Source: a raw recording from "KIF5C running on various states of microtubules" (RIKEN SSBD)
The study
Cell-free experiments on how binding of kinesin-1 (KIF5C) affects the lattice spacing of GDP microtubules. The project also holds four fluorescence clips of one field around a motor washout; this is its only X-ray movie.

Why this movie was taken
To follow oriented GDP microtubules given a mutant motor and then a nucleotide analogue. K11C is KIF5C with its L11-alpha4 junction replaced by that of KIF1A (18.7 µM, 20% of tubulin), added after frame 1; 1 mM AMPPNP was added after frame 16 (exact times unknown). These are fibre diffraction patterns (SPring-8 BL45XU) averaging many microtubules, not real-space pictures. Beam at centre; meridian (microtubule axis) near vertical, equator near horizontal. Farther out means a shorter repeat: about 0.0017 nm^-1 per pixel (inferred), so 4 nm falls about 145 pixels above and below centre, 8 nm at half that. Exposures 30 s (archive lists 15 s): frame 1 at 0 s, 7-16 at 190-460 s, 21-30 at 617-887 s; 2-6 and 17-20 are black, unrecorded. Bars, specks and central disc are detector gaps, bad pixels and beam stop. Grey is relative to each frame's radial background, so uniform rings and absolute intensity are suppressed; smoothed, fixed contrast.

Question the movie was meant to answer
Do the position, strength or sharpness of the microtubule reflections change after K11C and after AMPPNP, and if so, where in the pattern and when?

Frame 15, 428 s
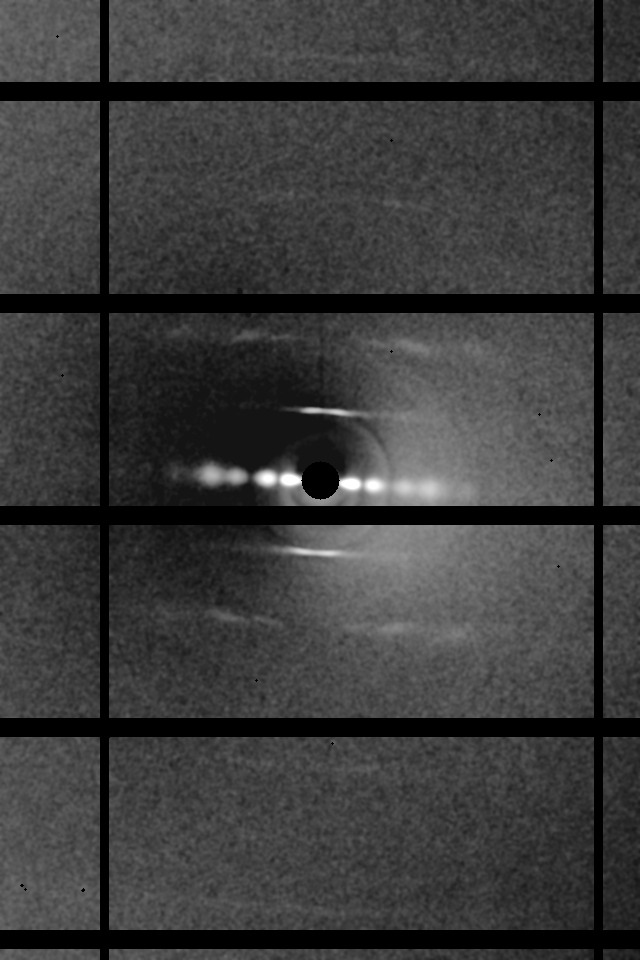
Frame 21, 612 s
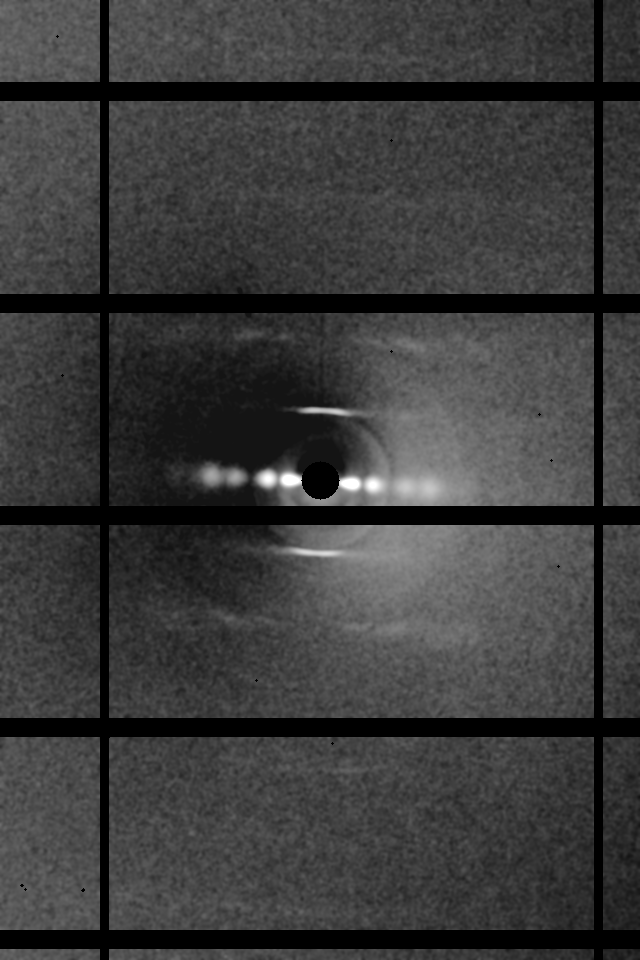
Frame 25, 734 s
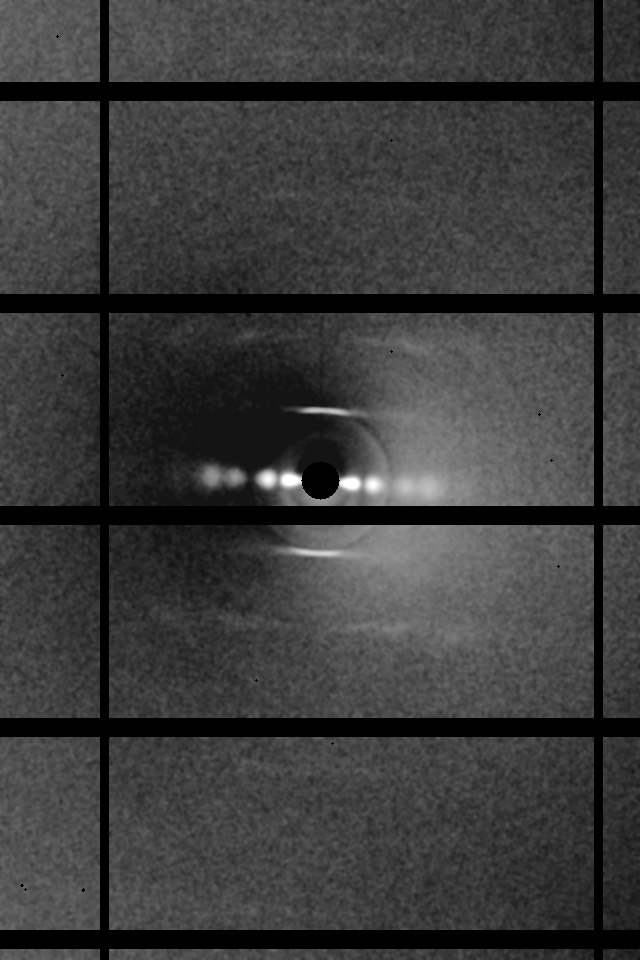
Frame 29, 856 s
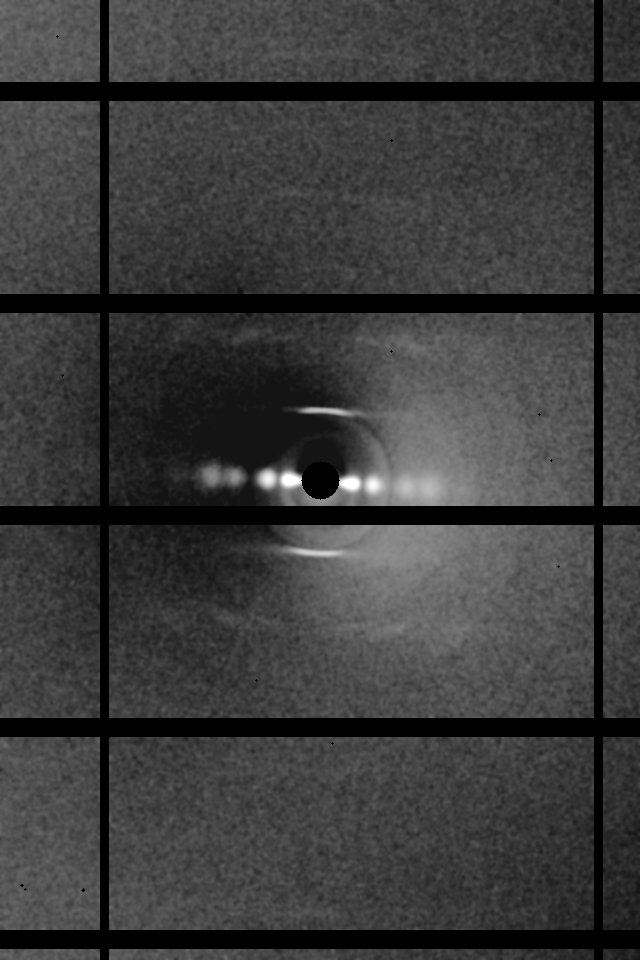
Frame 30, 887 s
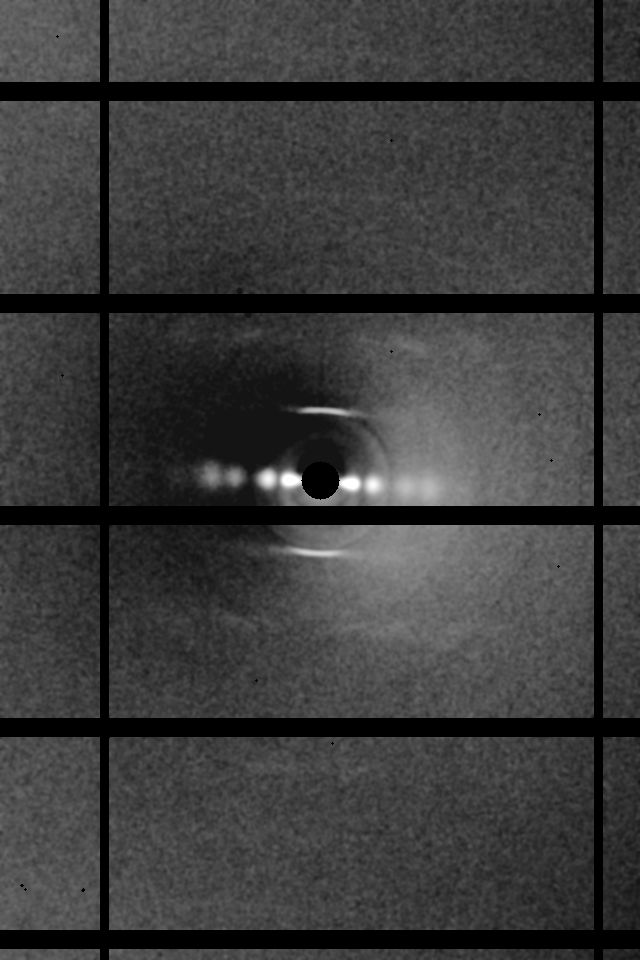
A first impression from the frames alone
Partial shortening of the lattice after AMPPNP while K11C stays bound in register. Seen: across the 459-612 s gap the axial lines move back outward, and the 8-nm spacing recovers roughly half or more of its shift. The 8-nm line keeps its narrow width and loses only about 5% over later exposures. The spacing then stays 0.2-0.4% above its 184-s value for over four minutes of further exposure. Established: AMPPNP normally holds kinesin in a strongly bound state, so release was not expected, but strong binding alone would not predict shortening. Inference: the nucleotide state of a bound head may set lattice length separately from occupancy, with the empty head expanding more than the AMPPNP head. Handling, dilution or salt during the addition could also contribute.

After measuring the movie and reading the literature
Microtubules partly re-shorten after AMPPNP while motor stays
In the one X-ray series available, microtubules that had lengthened by about 1% after a mutant kinesin was added shortened back by roughly half to two thirds across the gap in which a nucleotide analogue was added, although the signal of ordered bound motor hardly fell; the cause was not tested.

Whether AMPPNP itself caused the change cannot be decided here: there is one specimen, one addition, no buffer-only control and no raw intensities. What is seen is the change itself.

Kinesin-1 is known to stretch the GDP microtubule when it binds statically. This series asks what happens to that stretch when motors already on the microtubule are given AMPPNP.

The observation holds. The 8-nm meridional line, which comes from motors sitting once per tubulin dimer, moves inward by 0.80% between frame 7 and frames 13-16 and then stands still. After the unrecorded gap it is 0.41% further out, and in 10 of 10 later frames it lies outside the plateau yet inside its frame-7 position. The tubulin 4-nm lines agree: about +1.0% over the motor-free frame before AMPPNP and +0.5% after it, with 4 of 4 spots moving outward. A planted 0.42% change reads back as 0.41%, while rotation and mosaic blur give almost none. Equatorial features do not rescale with the meridian.

Processing could not have made the step, but it does shape the numbers. Undoing the radial-division ring leaves a 0.44% step and 65% recovery, but shrinks the earlier lengthening and removes the slow drift after frame 21. The recovered fraction also depends on definition, from 47% to 82% and once 95%. Each pattern averages many microtubules, so a changed mixture cannot be told from a uniform change.

The ordered motor signal did not fall across the gap: frame 21 is 1.02 of frame 16. Yet its spacing lies between frames 10 and 11, when that signal was 0.40-0.70. Spacing and ordered-motor signal are therefore decoupled in these pixels. Against reading this as constant occupancy, grey is background-normalised, an AMPPNP head may scatter differently, and under the strongest linearisation the signal later dips by 13%.

The best explanation (inferred, about 55%) is that AMPPNP-bound heads hold the lattice less extended than the preceding, probably nucleotide-poor, heads. The serious rival is the addition itself: dilution, salt, flow or temperature. The pattern rotated by 0.4 degrees across the gap, so the specimen was disturbed. Motor redistribution is possible. Radiation damage is less likely, because fading of the tubulin lines began during the lengthening.

Novelty is probably low. The experiment was designed for this comparison. The probable paper, Shima et al. 2018, could not be opened; I infer, without seeing it, that its Fig. 4 plots this spacing. The nearest review I opened groups the empty and AMPPNP states together as expanding. Buffer-only addition, and AMPPNP on motor-free microtubules, would decide the cause.

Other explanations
1. Handling, dilution, salt or temperature change on addition. For: same gap, the equator rotates 0.4 degrees, and published X-ray work ties axial repeat to temperature (title cited). Against: 8-nm signal and width unchanged. Not excluded; about 22%.

2. Partial motor release, or redistribution to fewer expanded microtubules. For: the signal dips up to 13% under the strongest linearisation, true occupancy is hidden, and an AMPPNP head may scatter differently. Against: no drop in frame 21, when most of the shortening had happened. About 13%.

3. Line-shape or processing effect. For: r(phi) flattens, the residual varies by bin, and the radial division biases heights by up to 0.07 px. Against: mosaic blur gives at most 0.1% and the step survives undoing the division. About 4%; it does explain much of the spread in recovery.

4. Geometry (distance, centre, tilt, rotation). Friedel pairing and a non-scaling equator argue against it. About 2%.

5. Radiation damage or disassembly relaxing the lattice. For: 4-nm lines fade throughout. Against: fading began while the lattice was lengthening, and the shift is a step. About 4%.

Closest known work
Nearest opened: PMC10022682 (review, passages opened). Same: static kinesin-1, without nucleotide or with AMPPNP, expands GDP microtubules. Different: it treats the two states together and gives no partial reversal on AMPPNP in the passages read. Left as possibly new: the apo-to-AMPPNP shortening with motor signal kept, seen once.

PMC6279379 (Shima 2018, not openable): probable source. A review says it shows by cryo-EM that AMPPNP-bound static kinesin-1 switches GDP tubulin towards a GTP-like form. Whether it states the apo-versus-AMPPNP spacing difference was not readable.

PMC5937683 (Peet 2018, not openable): per the same review, static kinesin-1 expands GDP microtubules by about 1.64 angstrom per tubulin. The nucleotide comparison was not readable.

PMC12186500 (review, passages opened): apo kinesin-1 expands the GDP lattice; no AMPPNP comparison in the passages read.

PMC6281474 (cryo-EM review, passages opened): kinesin-decorated GDP lattices described as compacted. Compatible with a state-dependent effect, but different preparations.

PMC4358365 (apo and AMPPNP kinesin-1/3 cryo-EM, passages opened): the microtubule surface is the same across its structures at about 7 angstrom, which gives no support for a state-dependent lattice; no time course or GDP-lattice spacing in the passages read.

PMC12228791 (opened): nothing on state-dependent spacing found.

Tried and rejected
Per-column vertical separation mixes in pattern rotation, so it was replaced by de-rotated Friedel pairs. Azimuthal-width fits of the integrated 8-nm arc were unstable before AMPPNP and not used. The first 4-nm fit had one box locked at zero by a dead pixel; masked in a check. The equatorial azimuthal-width test of disorder failed to converge; simulated mosaic blur was used instead. The slow relaxation after frame 21 was dropped as a claim because it vanishes when the radial-division ring is undone. My first draft matched frame 21 to frame 10 with the wrong signal range; corrected here to frames 10-11, 0.40-0.70. The contrast scale could not be calibrated, so three inversions were run. All 10 literature searches were used; none returned the source paper.

